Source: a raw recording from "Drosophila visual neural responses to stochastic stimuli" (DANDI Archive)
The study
The authors image neurons of the motion-detection circuit in the optic lobe of living fruit flies by two-photon microscopy during visual stimulation. They alter ion channel expression in single cell types to ask how input timing relates to the speed tuning of motion detection.

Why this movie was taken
It is one of many recordings, collected to measure response dynamics of individual cell types with and without channel manipulation. This is a female control fly (Tm3_ArcLD, no manipulation listed); other flies carry slowpoke or cacophony RNAi in Tm3. Tm3 neurons, excitatory medulla inputs to T4, express the voltage indicator ArcLight, which dims slightly on depolarisation. One fluorescence panel, 930 nm excitation, grey, fixed contrast, gamma 0.8, 1 px smoothing, enlarged 2x. It is a mid-session excerpt (raw frames 5356-6135 of 10060), 4 averaged per frame, about 0.31 s apart, 0-59.69 s at the stated 13 Hz (the series header says 3 Hz, taken as an error). Frames appear already motion-corrected, so black margins and jumps may occur; bleaching is uncorrected. Stimulus content and times, scale and orientation are not recorded. Voltage signals may be too small to see; horizontal stripes or uniform flicker are probably stray stimulus light.

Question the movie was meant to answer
Does ArcLight fluorescence in control Tm3 neurons change over time during a visual-stimulus session, and if so where and how fast?

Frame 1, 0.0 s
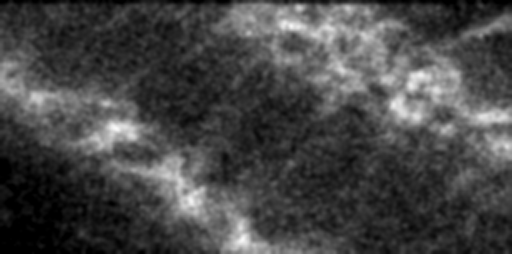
Tm3 neurons in the fly's optic lobe are at rest or signalling around some unknown baseline here, and a single frame cannot tell which. Each Tm3 is a columnar cell that, from other work, receives L1's glutamate in medulla layers M1 and M5, sends its output to M9/10 (PMC6845231) and continues to the lobula. L1 hyperpolarises to brightening and its glutamate inhibits through a chloride channel, so light should release Tm3. That single synapse is not the whole story, because GABAergic inhibition also shapes the ON response (PMC6845231). Tm3 depolarises to light increments and excites T4 dendrites with acetylcholine (PMC7069908), where inputs of differing timing are compared to detect moving bright edges.

ArcLight sits in the Tm3 membrane, so its brightness reflects both how much membrane is packed together and voltage, with depolarisation causing slight dimming. The labelled arbors form two bands separated by dim neuropil: a narrow, beaded one, as expected where neurites from neighbouring columns cluster in a layer, and a broader meshwork. These are probably different Tm3 arbor layers, though their identity is unconfirmed. Ring-like outlines in the meshwork fit membrane label around somata or bundled neurites, and a thin process beside it may be a single neurite or tract.

The experiment asks how quickly, and in which arbors, this control membrane signal changes with ion channels intact.

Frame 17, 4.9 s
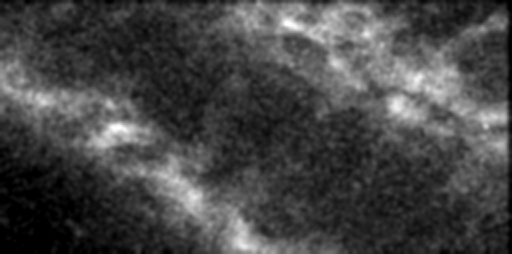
The Tm3 arbors hold a steady pattern for about 4 s, then the brain shifts sideways and the membrane detail briefly softens. From 4.3 s a side alignment margin appears, and at 4.9 s fine contrast falls by roughly a tenth in both bands. Within that blur the ring-like outline in the broad meshwork loses its clear centre. Neurites cannot rebuild in under a second, and depolarisation would dim ArcLight without smearing outlines, so movement during scanning, perhaps with a little displacement in depth, fits better. In tethered flies, muscle contractions or haemolymph pulsation commonly move the brain this way.

Before that, both bands dim together by about 2-4% at 1.2-1.8 s and recover by 2.2 s, too slightly to notice by eye and without a matching loss of sharpness. Widespread Tm3 depolarisation would dim ArcLight like this, but the neuropil between the bands dims as much, so a change in excitation or tissue position is at least as likely. Tm3 responses, typically lasting fractions of a second, could otherwise be hidden by noise and averaging.

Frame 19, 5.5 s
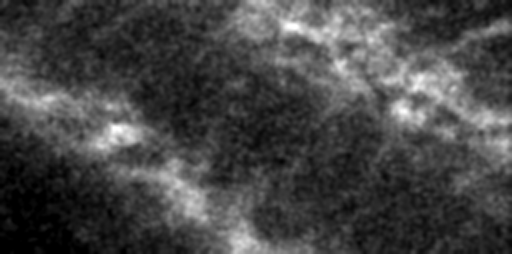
The brain recoils between 5.2 and 5.5 s, bringing the Tm3 arbors back toward their earlier view. At 5.2 s both bands are still as blurred as at 4.9 s and the side alignment margin is still wide. By 5.5 s the margin has gone and the broad meshwork has regained its full membrane contrast, with its dark centre partly enclosed again. The narrow band recovers only in part, and the whole pattern remains slightly offset.

This quick reversal strengthens the case for a brief displacement over any remodelling of neurites. A passing muscle contraction with elastic recoil of the tissue would fit, though its source is not visible. The narrow band's slower recovery suggests the two arbor layers did not move quite alike. Neither band dims beyond its usual scatter as the image sharpens, so no widespread Tm3 depolarisation stands out, but motion of this size could easily mask ArcLight's small voltage signal.

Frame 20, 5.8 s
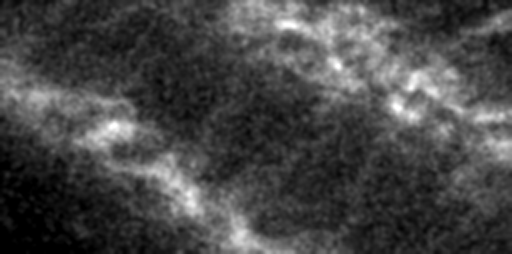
The brain is still settling: the whole Tm3 pattern slides back by less than a tenth of the narrow band's thickness between 5.5 and 5.8 s, while the membrane detail stays about as sharp. This is mainly a sideways movement, and nothing here requires a new depth.

In the broad meshwork the dark centre and the oval space beside it are the same ones seen before the shift. Their borders, and the shape of the narrow band's largest clump, look different in this single frame, but differences of that size between neighbouring frames are about what photon noise produces. They are therefore weak evidence for neurites entering or leaving focus, and they cannot be read as depolarisation either. The total signal of each band stays within its usual frame-to-frame scatter, so any Tm3 response here is smaller than a few per cent.

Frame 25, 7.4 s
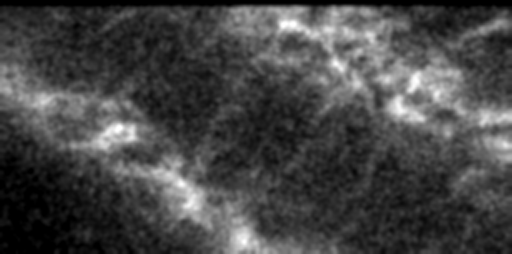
The brain drifts slowly again rather than coming to rest, carrying the Tm3 arbors with it. The alignment margin returns at 6.2 s, reaches its full width by 6.8 s and then holds to 7.4 s, a slower movement than the jump at 4.9 s and still less than a tenth of the narrow band's thickness. Gradual muscle tension or creep of the tissue would fit, though neither can be seen. It also means that settling at 5.8 s was not final.

Membrane contrast in the meshwork is fully back, with the ring and its neighbouring gap both present. With these frames averaged, thin strands cross the neuropil at a steep angle to the bands, reaching from the narrow band toward the meshwork. They run as columnar Tm3 neurites linking layers should, so the two bands probably are parts of the same cells.

Neither band dims beyond its frame-to-frame scatter, so no depolarisation can be identified.

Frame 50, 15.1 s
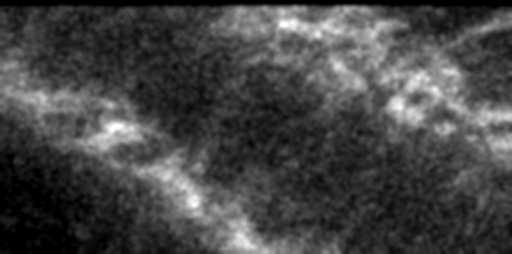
The brain now holds nearly still, and the Tm3 arbors keep the same layout for almost 8 s with no recognisable voltage response. The alignment margin only wavers by a small amount, so the slow drift I described at 7.4 s did not continue.

In this quiet stretch the ring, its neighbouring gap and the strands crossing the neuropil are the same throughout once frames are averaged. Frame-to-frame differences in the membrane outlines are no larger than photon noise, so there is no need to invoke neurite movement or jitter in depth.

Both bands dip by about 2-3% at 13.8 s and recover by 14.5 s. The neuropil dips with them and the margin narrows at the same time, so a small movement is the simpler explanation than shared Tm3 depolarisation. Neither band dims steadily over these seconds. That does not mean Tm3 is silent: each cell views its own patch of space, so if the stimulus varies across the visual field, columns could depolarise at different times and their small ArcLight signals would largely cancel across a band.

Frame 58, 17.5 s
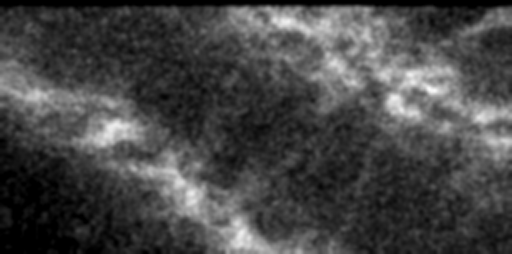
The Tm3 arbors keep the same layout until about 16.9 s, then the brain moves, displacing the broad meshwork by 17.5 s. Meshwork contrast drops by about a tenth at 17.2 s, and at 17.5 s this band sits further from its usual place than the narrow band does. The two layers therefore do not move as one rigid sheet, and local distortion or movement during the scan fits better than a simple slide.

The ring's dark centre partly fills and its upper wall looks flattened at 17.5 s, but this coincides with the blur and displacement. Averaged with the frame before it, the ring is blurred but still recognisable. A ring distorted in a moving frame says little about what it encloses, so both woven neurites and a membrane around a cell body remain possible.

Neither band dims together, so Tm3 depolarisation still cannot be identified.

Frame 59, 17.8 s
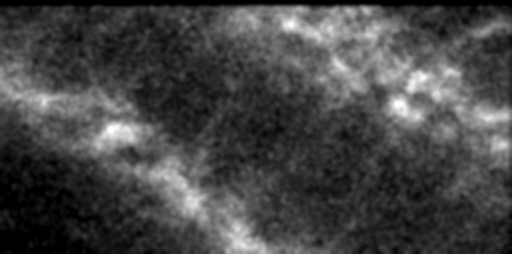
The brain recoils from the shift at 17.5 s, and within 0.3 s the broad meshwork slides back close to its usual place. Its dark centre is clear again, enclosed by the same upper and lower knots of membrane as before, so the flattened outline at 17.5 s came from tissue motion and not from any change in the neurites. Membrane contrast in both bands is still slightly low, as if the brain has not fully come to rest.

In the narrow band the largest clump keeps its place. Its core looks more compact in this frame, but that change is within photon noise, so it can be read neither as Tm3 hyperpolarisation, which would brighten ArcLight, nor as refocusing. The total signal of each band stays within its usual scatter.

Such a displacement and return in about half a second again suggests a brief contraction with elastic recoil, though its source is not visible.

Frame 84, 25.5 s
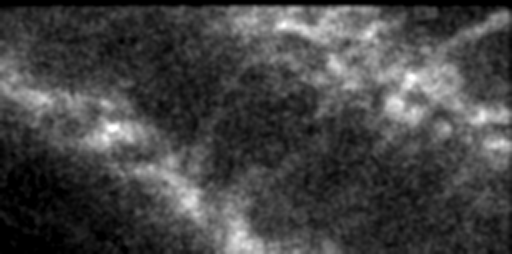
The brain makes a slow excursion and returns in steps, carrying Tm3 arbors whose layout stays the same. The upper alignment margin is gone from 18.8 to 20.6 s, while a slight side margin fades by about 20 s. The upper margin comes back to a partial width by 21.2 s, holds there until about 24 s, and reaches its starting width only by 24.9-25.5 s. A gradual change in muscle tension would fit, though its source remains unseen.

Throughout, the broad meshwork keeps the same two dark gaps, each bordered by membrane, with a small knot below the second one. The strands crossing the neuropil also persist: averaged over these seconds they run at a steep angle to the bands and reach from the narrow band almost to the meshwork, as columnar Tm3 neurites should. The thin process beside the meshwork approaches its edge but fades before a join can be seen.

Neither band shows sustained dimming, so Tm3 depolarisation remains unresolved.

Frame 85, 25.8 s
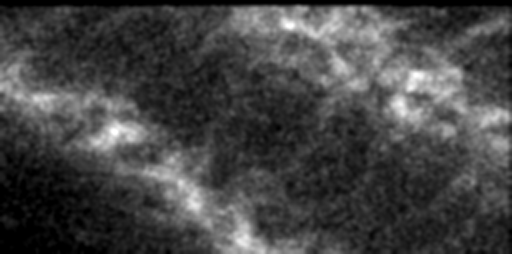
The brain makes a small sideways jump within 0.3 s, moving the broad meshwork back past its usual place, while the focal slice of Tm3 arbors changes little. Meshwork contrast falls only slightly and the narrow band becomes a little sharper, so a depth change is not needed to explain this frame.

The inner part of the thin process dims by about 15% as the tissue slides, and can no longer be followed as far toward the meshwork. It recovers too little light per frame to tell this from noise and displacement, so the fading is not good evidence of a Tm3 response. It also leaves the process's connection to the arbors unproven.

The two dark gaps and the knots around them are the same structures as before; their altered outlines are within photon noise. Neither band as a whole departs from its usual frame-to-frame scatter, so no depolarisation can be identified.

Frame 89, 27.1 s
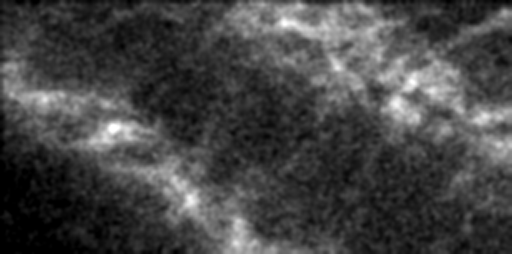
The brain drifts slowly again, and the Tm3 arbors are carried along with little change in membrane detail. The upper alignment margin thins over about a second and is gone by 26.8 s, as it was at 18.8-20.6 s, so these slow excursions recur. At 27.1 s a margin opens on the side that had none until now, so the brain has also begun to move sideways in a new direction. Changing muscle tension is a plausible cause, but it cannot be seen here.

The thin process is back at its average strength by 26.2-26.5 s. It again reaches toward the broad meshwork, though a join is still not resolved. The two dark gaps and their bordering knots remain, and membrane contrast stays normal in both bands, so nothing points to a tilt or depth shift.

The narrow band is about 3% dimmer at 27.1 s while the meshwork loses about 1%. Tm3 depolarisation could do this in one layer first, but the dimming arrives with the new sideways movement, so position is the simpler cause.

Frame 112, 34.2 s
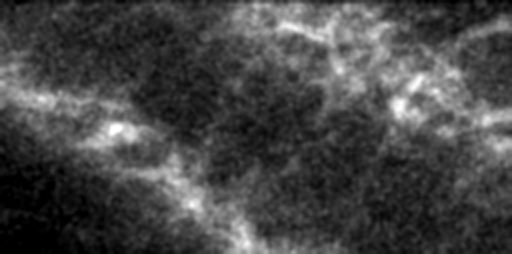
The brain wanders in several steps, ending with a sharp sideways jolt, while the Tm3 arbors keep their layout. The new side margin peaks at 27.4 s and fades within about a second. The upper margin then grows to its widest at 29.2-29.8 s, settles at an intermediate width until 33.5 s and vanishes abruptly at 33.8 s, as a margin on the opposite side opens and closes between 33.2 and 34.2 s. Meshwork contrast drops by about a tenth at 33.5 s, so this last step was fast enough to blur the membrane. Slowly changing muscle tension could explain the drift, and a brief contraction the jolt, but neither is visible.

Averaged over the interval, the broad meshwork keeps its two dark gaps and the knots around them, and the same strands cross the neuropil. The thin process still fades before reaching the meshwork.

Both bands and the neuropil between them dim by about 3% at 32.9 s, just before the jolt. A shared Tm3 depolarisation is possible, but movement or a change in excitation would dim all three together just as well.

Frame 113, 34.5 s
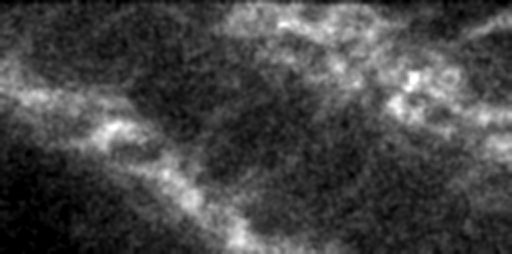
The brain is nearly at rest again after the jolt at 33.8 s, and the Tm3 arbors are cut at much the same level as 0.3 s earlier. Membrane contrast is normal in both bands, the match to the usual pattern is unchanged, and the tissue slides only slightly, so there is no sign of a jump in depth.

In the broad meshwork both dark gaps and their main knots are in place. A small closed ring of membrane seems to appear beyond the main gap, but differences of this size between single frames are what photon noise gives, so it cannot be taken as a new structure coming into focus. The same applies to the narrow band's bright core, which looks arched here, and to the thin process, which looks straighter.

Neither band departs from its usual brightness, so no Tm3 response can be identified, and the ongoing motion is now too small to hide a large one.

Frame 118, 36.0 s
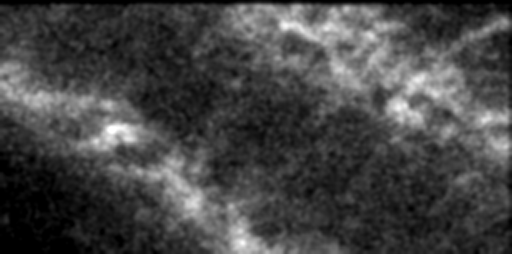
The brain takes a small step at 34.8 s and then holds it, so the Tm3 arbors keep almost the same focal slice with no recognisable voltage response. The upper alignment margin returns in that step and stays, and a faint side margin by 35.7-36.0 s shows a little lateral movement as well. Membrane contrast remains normal in both bands, which argues against passage through several depths.

With these frames averaged, the broad meshwork shows its two dark gaps, the knots above and below the main one, and the strands crossing the neuropil, as before. The small closed ring suspected at 34.5 s does not hold together from frame to frame, so it was probably noise in a single frame and not a membrane-bound profile. The narrow band's bright core stays in one place, and its changing outline is also within noise.

Neither band dims beyond its usual scatter, so Tm3 depolarisation remains unresolved.

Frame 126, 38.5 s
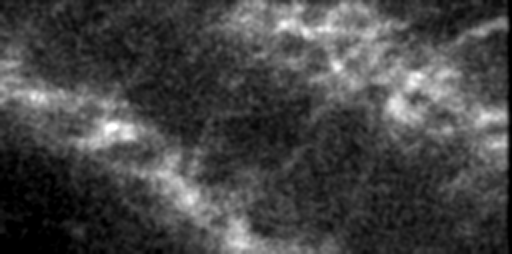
The brain relaxes into another slow drift, then shifts sideways at the end, while the Tm3 arbors keep their layout and show no recognisable voltage response. The upper alignment margin disappears within about a second and a slight side margin takes its place. That side margin widens abruptly at 38.5 s, so the last step is lateral. Membrane contrast barely changes with it.

In the broad meshwork both dark gaps persist throughout, and the apparent filling of the second one in single frames is within photon noise.

The oblique strands that cross the neuropil are most convincing when the interval's frames are averaged: they run steeply from the narrow band toward the meshwork, with a spacing that repeats along the bands. A regular series of linking neurites is what an array of columnar Tm3 cells should give. Even so, this optical section does not show that each strand belongs to one cell.

The narrow band keeps its bright core and neither band dims steadily, so any Tm3 signals remain hidden.

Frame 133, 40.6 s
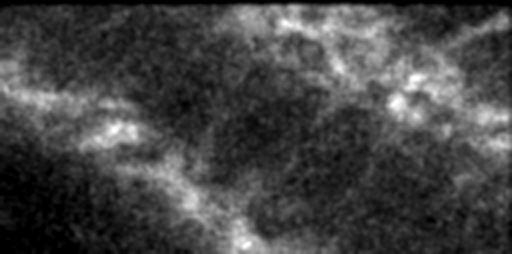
The brain recovers from its sideways step and then drifts in another direction, carrying the Tm3 arbors with it and showing no recognisable voltage response. The side margin shrinks over about a second and is gone by 39.4 s, while the upper one appears at 39.7 s and widens by 40.6 s.

The strands between the bands remain where they were. They look clearer in some frames, such as 39.1 s, and fainter in others, but that tracks the noise: averaged over these seconds they are as strong as before and cross nearly the whole neuropil. Their steep angle and constant position fit columnar Tm3 neurites passing between arbor layers.

In the broad meshwork the main dark gap keeps its place, and the changes in its outline are no larger than noise, so no jitter in depth needs to be invoked. The narrow band is particularly sharp at 38.8 s, perhaps because the tissue pauses there. It keeps its bright core, and neither band dims steadily.

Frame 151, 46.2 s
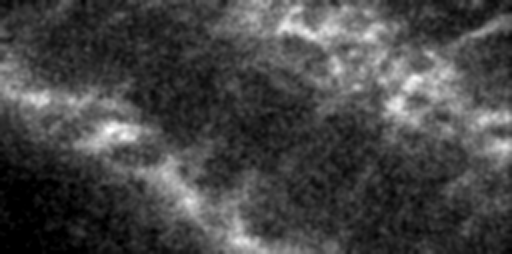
The brain is restless in the second half of this interval, and between about 44.9 and 45.8 s it moves enough to blur the Tm3 arbors more than at any time so far. The upper alignment margin is steady only until 42.2 s, then comes and goes several times before vanishing at 45.8 s, and a side margin opens at 44.6 and again at 45.8 s. Meshwork contrast falls by about a quarter at 45.5 s, while the narrow band loses about a tenth. By 46.2 s most of the detail is back. The unequal loss suggests the meshwork left focus more, or was distorted more, than the narrow band, as a tilt or local deformation would do. A stronger muscle contraction is a plausible but unseen cause.

Both bands and the neuropil dim by about 2-4% at 45.2 s, but they dim as they blur, so this cannot be credited to Tm3 depolarisation.

Outside that event the two dark gaps, the thin process and the strands crossing the neuropil are unchanged in the averaged frames, so the displacement left no lasting trace in the arbors.

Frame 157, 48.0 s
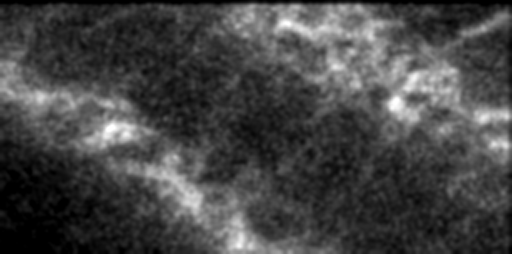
The brain settles after the blur around 45.5 s, then drifts out again, carrying the Tm3 arbors with no recognisable voltage response. Membrane contrast is fully restored by 46.5-46.8 s with no alignment margin, which shows that the arbors returned to their earlier focal slice. The upper margin is back clearly by 47.4 s and holds to 48.0 s, with a slight side margin from 47.7 s suggesting a small lateral step as well.

In the broad meshwork both dark gaps are in place in the averaged frames. At 48.0 s the lower knot looks compact and bright. Hyperpolarisation could brighten ArcLight there, but this knot varies by about 5% from one frame to the next with no persistence, as expected of photon noise, so a single bright frame says nothing about voltage or focus.

The thin process still fades short of the meshwork. The narrow band's core keeps its place, and neither band dims steadily.

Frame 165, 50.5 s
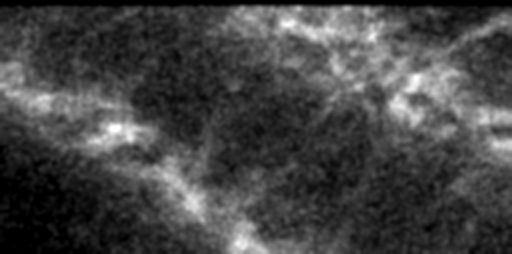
The brain stays near its displaced position until 49.8 s and then takes one further small step, so the Tm3 arbors keep their layout with no recognisable voltage response. The upper alignment margin is constant up to that point, widens at 50.2 s and holds at 50.5 s, while the slight side margin seen at 48.0 s has faded by the end.

In the broad meshwork the lower knot looks compact and bright in some frames and spread out in others. A repeated Tm3 voltage response could make it flicker, but its brightness in one frame does not predict the next and its scatter is what photon noise gives. No rhythm can be read from it.

The strands leaving the meshwork and rising from the narrow band belong to the same set that crosses the neuropil in the averaged frames, which supports columnar Tm3 neurites running between layers. The narrow band keeps its core, and neither band dims steadily.

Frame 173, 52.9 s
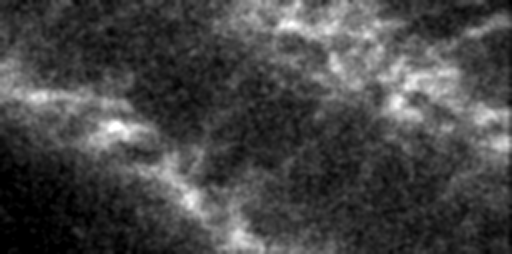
The brain comes back from its latest excursion, moving fast enough at 52.0 s to blur the Tm3 arbors, and shows no recognisable voltage response. The upper alignment margin is constant until 51.7 s, shrinks from 52.0 s and is gone by 52.9 s, when a faint side margin appears. Meshwork contrast drops by about a tenth at 52.0 s and recovers by 52.3 s, while the narrow band hardly changes.

At that moment the main and second dark gaps seem to run together into an oblique channel. Averaged with the frames on either side they remain two gaps with membrane between them, so the channel is better explained by blur and noise than by a real opening. It therefore gives no evidence on whether the gaps are spaces among woven neurites or unlabelled cells.

The strands between the bands persist in the averaged frames, although they look faint in single ones. That favours real Tm3 neurites over noise. Neither band dims steadily.

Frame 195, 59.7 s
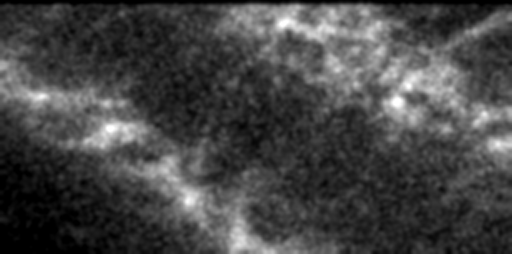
The brain makes two more small excursions, carrying the Tm3 arbors with no recognisable voltage response. The upper alignment margin appears at 54.5 s, is gone from 56.9 to 59.1 s and returns by 59.4-59.7 s. A side margin is widest at 56.9 s as the upper one disappears, so that step is partly lateral.

In the broad meshwork the main and second dark gaps stay distinct in the averaged frames. The lower knot ends compact and bright, but within its frame-to-frame scatter, so this is not evidence of hyperpolarisation or refocusing. The thin process still fades short of the meshwork, with no join resolved.

Strands at a steep angle to the bands cross nearly the whole neuropil in the averaged frames, at regular spacing, and are probably columnar Tm3 neurites linking the two arbor layers.

Across the minute both bands keep their layout and lose only about 2-3% of their brightness, a loss the neuropil shares, as slow bleaching or creep in focus would give. Tm3 may still be responding, but finding it would need motion-matched, stimulus-aligned averaging of individual arbors.

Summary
Tm3 neurons carry brightness-increment signals from the outer medulla to T4. From other work, L1's glutamatergic inhibition, together with GABAergic inhibition, shapes this ON response (PMC6845231). Light depolarises Tm3, which excites T4 dendrites with acetylcholine; these compare inputs of differing timing to detect moving bright edges (PMC7069908). ArcLight in the Tm3 membrane should dim slightly with each depolarisation.

Here the Tm3 arbors kept one layout for the whole minute: a narrow, beaded band and a broader meshwork, probably different arbor layers, joined across dim neuropil by thin strands. What changed was mostly the position of the tissue. The brain made slow excursions lasting seconds, each less than about a tenth of the narrow band's thickness. It also made fast movements that blurred the membrane near 4.9-5.2, 17.2-17.5, 33.5, 45.2-45.8 (the strongest) and 52.0 s. Between these events, changes in membrane outline from frame to frame were no larger than photon noise. Muscle tension or pulsation could drive the movement, but neither was visible. No voltage response could be separated from motion and shared brightness changes.

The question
This movie answers the question only partly. Both bands lose about 2-3% of their brightness over the minute, mostly after the first 17 s, and the neuropil between them loses as much, as slow bleaching or creep in focus would give. Both also dip together by about 2-4% for under a second, at 1.2-1.8, 13.8, 32.9 and 45.2 s. The neuropil dips too, and three of these dips fall within about a second of a movement, so excitation or position explains them at least as well as depolarisation. Small patches within the bands vary by only a few per cent with almost no persistence from frame to frame.

Neither band shows a significant rhythm. A regular 10 s cycle of 1% amplitude would have been found in either. In another control Tm3 fly both bands varied by about 2-3% at that period, although sharpness varied too, so it may not be voltage. Where and how fast Tm3 depolarises is therefore not answered. Irregular or brief responses, or columns signalling at different times, would still be hidden, and without stimulus times no change can be tied to light. This is not evidence that Tm3 was silent.

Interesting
1. The brain moves on two timescales, with sub-second jolts and excursions over seconds, and during the strongest jolt (45.5 s) the meshwork blurs far more than the narrow band. The tissue may tilt or deform instead of sliding as one piece. This could reflect muscle contractions and slow changes in muscle tone. I am fairly sure of the motion but unsure of its cause. Filming the legs and proboscis while tracking a voltage-insensitive membrane marker would test this.

2. The meshwork surrounds the same two dark gaps throughout; they seemed to merge only in the blurred frame at 52.0 s. They are less than half as wide as the spacing of the linking strands. They could be spaces filled by unlabelled columnar neurites, glia or tracheae, or unlabelled cell bodies, and this movie cannot decide. A z-stack with glial and nuclear markers, or comparison with the connectome, could identify them.

3. At least three strands cross the neuropil at a steep angle, at regular spacing, and persist all minute when frames are averaged. They are probably Tm3 neurites linking the two arbor layers within columns. I am confident that they are real and moderately confident of their identity; single cells cannot be told apart here. Sparse labelling of single Tm3 cells with layer markers would test this and identify the bands.

